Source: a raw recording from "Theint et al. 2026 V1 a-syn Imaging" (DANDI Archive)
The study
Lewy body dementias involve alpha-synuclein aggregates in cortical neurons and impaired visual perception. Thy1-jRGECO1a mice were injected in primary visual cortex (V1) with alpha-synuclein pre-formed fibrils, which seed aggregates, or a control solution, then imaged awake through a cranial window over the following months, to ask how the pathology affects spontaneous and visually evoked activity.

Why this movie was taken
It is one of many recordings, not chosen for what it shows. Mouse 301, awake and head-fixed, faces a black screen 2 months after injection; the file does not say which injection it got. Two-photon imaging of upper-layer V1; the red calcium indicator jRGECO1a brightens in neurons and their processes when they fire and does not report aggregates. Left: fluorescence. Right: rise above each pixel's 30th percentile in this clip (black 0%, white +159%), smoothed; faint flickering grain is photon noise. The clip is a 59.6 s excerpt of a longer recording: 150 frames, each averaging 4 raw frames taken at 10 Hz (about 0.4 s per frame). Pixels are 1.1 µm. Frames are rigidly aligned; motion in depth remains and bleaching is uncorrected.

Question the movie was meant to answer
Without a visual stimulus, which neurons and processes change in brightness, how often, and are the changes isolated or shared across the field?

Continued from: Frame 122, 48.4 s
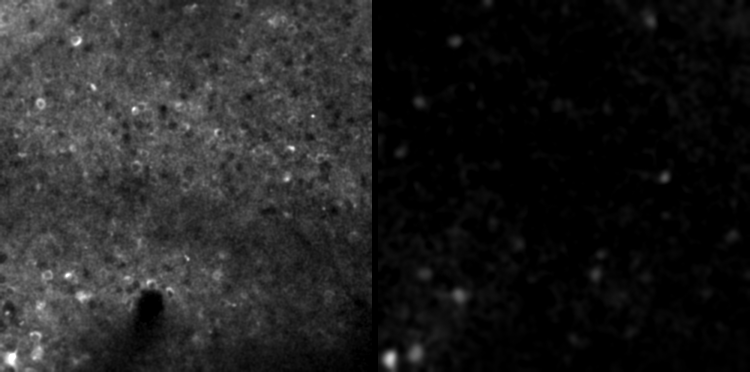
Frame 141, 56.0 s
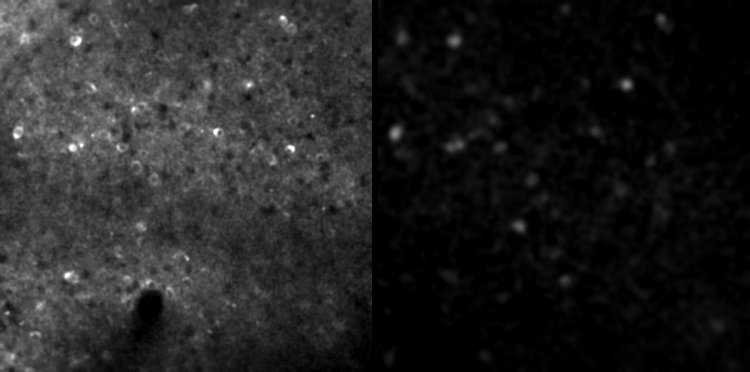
The network falls nearly silent after the shared event, then individual cells restart firing one after another with only faint common input. By 49.6 s the corner cell and the soma left of the vessel are near baseline, and about 50 to 51 s almost nothing is active. At 51.6 s the upper-left soma bursts, and by 52.4 s an upper-right soma is modestly active.

A soma to the right of the vessel brightens from 52.8 s and peaks at 53.2 s, and the corner cell nearly saturates the display at 53.6 s, while neuropil signal stays low, which favours separate bursts over common drive. At 54.8 s the upper-right soma brightens strongly and the corner cell bursts again as neuropil rises about 6%. By 55.6-56.0 s the left-edge cell, the upper-left soma and several mid-field somata are more active. Because this neuropil rise is no larger than fluctuations during earlier lulls and only two to five sites are active at once, it is weak, staggered firing rather than a clear shared event.

The corner cell drops to near baseline over three frames from 54.8 to 56.0 s. Calcium clearance with some tapering firing accounts for this comfortably.

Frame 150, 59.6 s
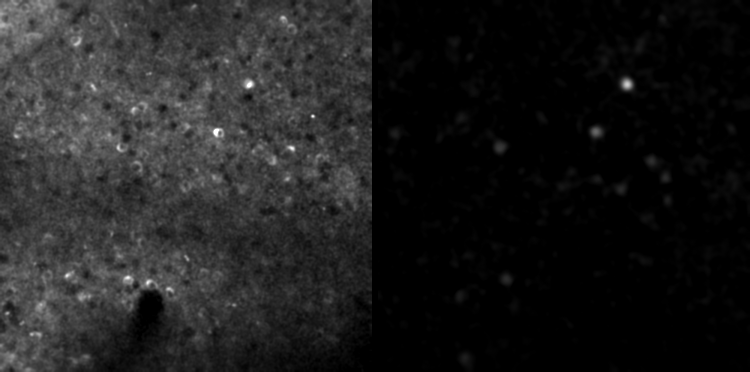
The scattered activity fades, and the movie closes with a few neurons firing against a quiet background. By 56.8 s neuropil signal and most mid-field somata have fallen, and the left-edge cell is back at baseline two frames after its activity began to drop, as calcium clearance predicts once firing stops.

An upper-field soma right of centre peaks at 56.4 s and fades through 57.2 s, then jumps almost to display saturation at 57.6 s and stays there at 58.0 s. Neuropil brightens only about 3% at that time, within its usual fluctuation, so this is essentially a single cell's burst. The mid-field soma below it weakens at that moment and a static punctum holds, which also favours a real burst. The upper cell decays by 59.2 s. Both somata then rise together at 59.6 s, so they may share local input, although one coincidence cannot show this.

Over the minute, irregular shared events, frequent in the first half and rare in the second, alternate with isolated bursts. Without the injection's identity, neither can be attributed to alpha-synuclein.

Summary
Pyramidal neurons in upper-layer V1 fire on local and shared input. Each burst admits calcium that brightens jRGECO1a; in such mice the signal halves in under 0.2 s (PMC6181368), so cells that stay bright for several frames are probably still firing. The clip opens into its largest shared event: by 0.8 s neuropil signal is about 25% above rest and roughly a third of the sites that ever brighten are active together, led by two strong neurons left of the vessel. Further shared events peak at 8.8 s (21%), 14.8 s (weak, 10%), 22.0 s (18%), 29.6-30.4 s (two peaks, 23 and 20%) and 48.0 s (15%). Each recruits a different subset of somata and ends within about 2 s. Between them single cells burst in near-silent lulls. After 31 s the network becomes quieter: the average number of active sites per frame falls from about six to two, although bleaching lowers resting signal by only about 7%. Common input probably drives the events. Arousal is one candidate, but in other mice most excitatory V1 neurons did not respond to running in darkness (PMC5030095). Dark gaps between cells and static puncta keep their outlines through most events, so depth movement probably explains little of the turnover.

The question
The movie answers this in part. Activity is both isolated and shared. Scattered somata and neuropil rise together at 0.8, 8.8, 22.0 and 29.6 s, whereas at 38.4, 57.6 and 59.6 s one or two somata dominate a quiet field. Shared events come every 6-8 s until about 30 s, then only once more, about 18 s later; each recruits a minority of visible cells. Some somata burst repeatedly: the upper cell of the strong pair about nine times, nearly all before 31 s, and the lower-left corner cell four times, all after 46 s. Fine processes brighten only occasionally, and with firing: the neurite of the upper strong cell at 0.8 s, the left mid-field branches at 8.8 and 14.8 s, and the process of a mid-field soma at 22.0 and 23.6 s, each time that soma bursts. Spike rates remain unknown, because bursts saturate the display and a frame lasts 0.4 s. With one mouse and unknown injection, the movie cannot show an alpha-synuclein effect.

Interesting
1. Neighbours separate. Of the strong pair, the upper cell bursts at 12.4 s while the lower barely responds, and the lower fires at 5.2 and 21.6 s while the upper is weak or silent; yet both join at 0.8 and 8.8 s and start together at 16.4 s. Nearby cells may share a global drive but receive different local inputs. Confidence is moderate to high; pairwise correlations over the full recording would test it.

2. Left mid-field dendrites brighten with the same shape in the shared events at 8.8 and 14.8 s, and only as a faint glow at 30.8 s. Shared input may trigger back-propagating or local dendritic spikes. Body movement bringing the same depth into view is less likely, because the dark gaps around the branches do not change. Confidence is moderate; a calcium-insensitive second fluorophore plus running and pupil records would settle it.

3. Activity declines and its leaders change. The mid-field soma bright at 0.0, 22.0 and 23.6 s is silent after about 31 s, when the soma above it, an upper-left cell and the corner cell lead. State or active ensembles may shift within a minute. Slow depth drift contributes something, since one static punctum gradually brightens while others dim, but the pattern of dark gaps barely changes. Confidence is moderate for the decline and low for its cause; longer recordings with running, pupil and a reference z-stack would test it.

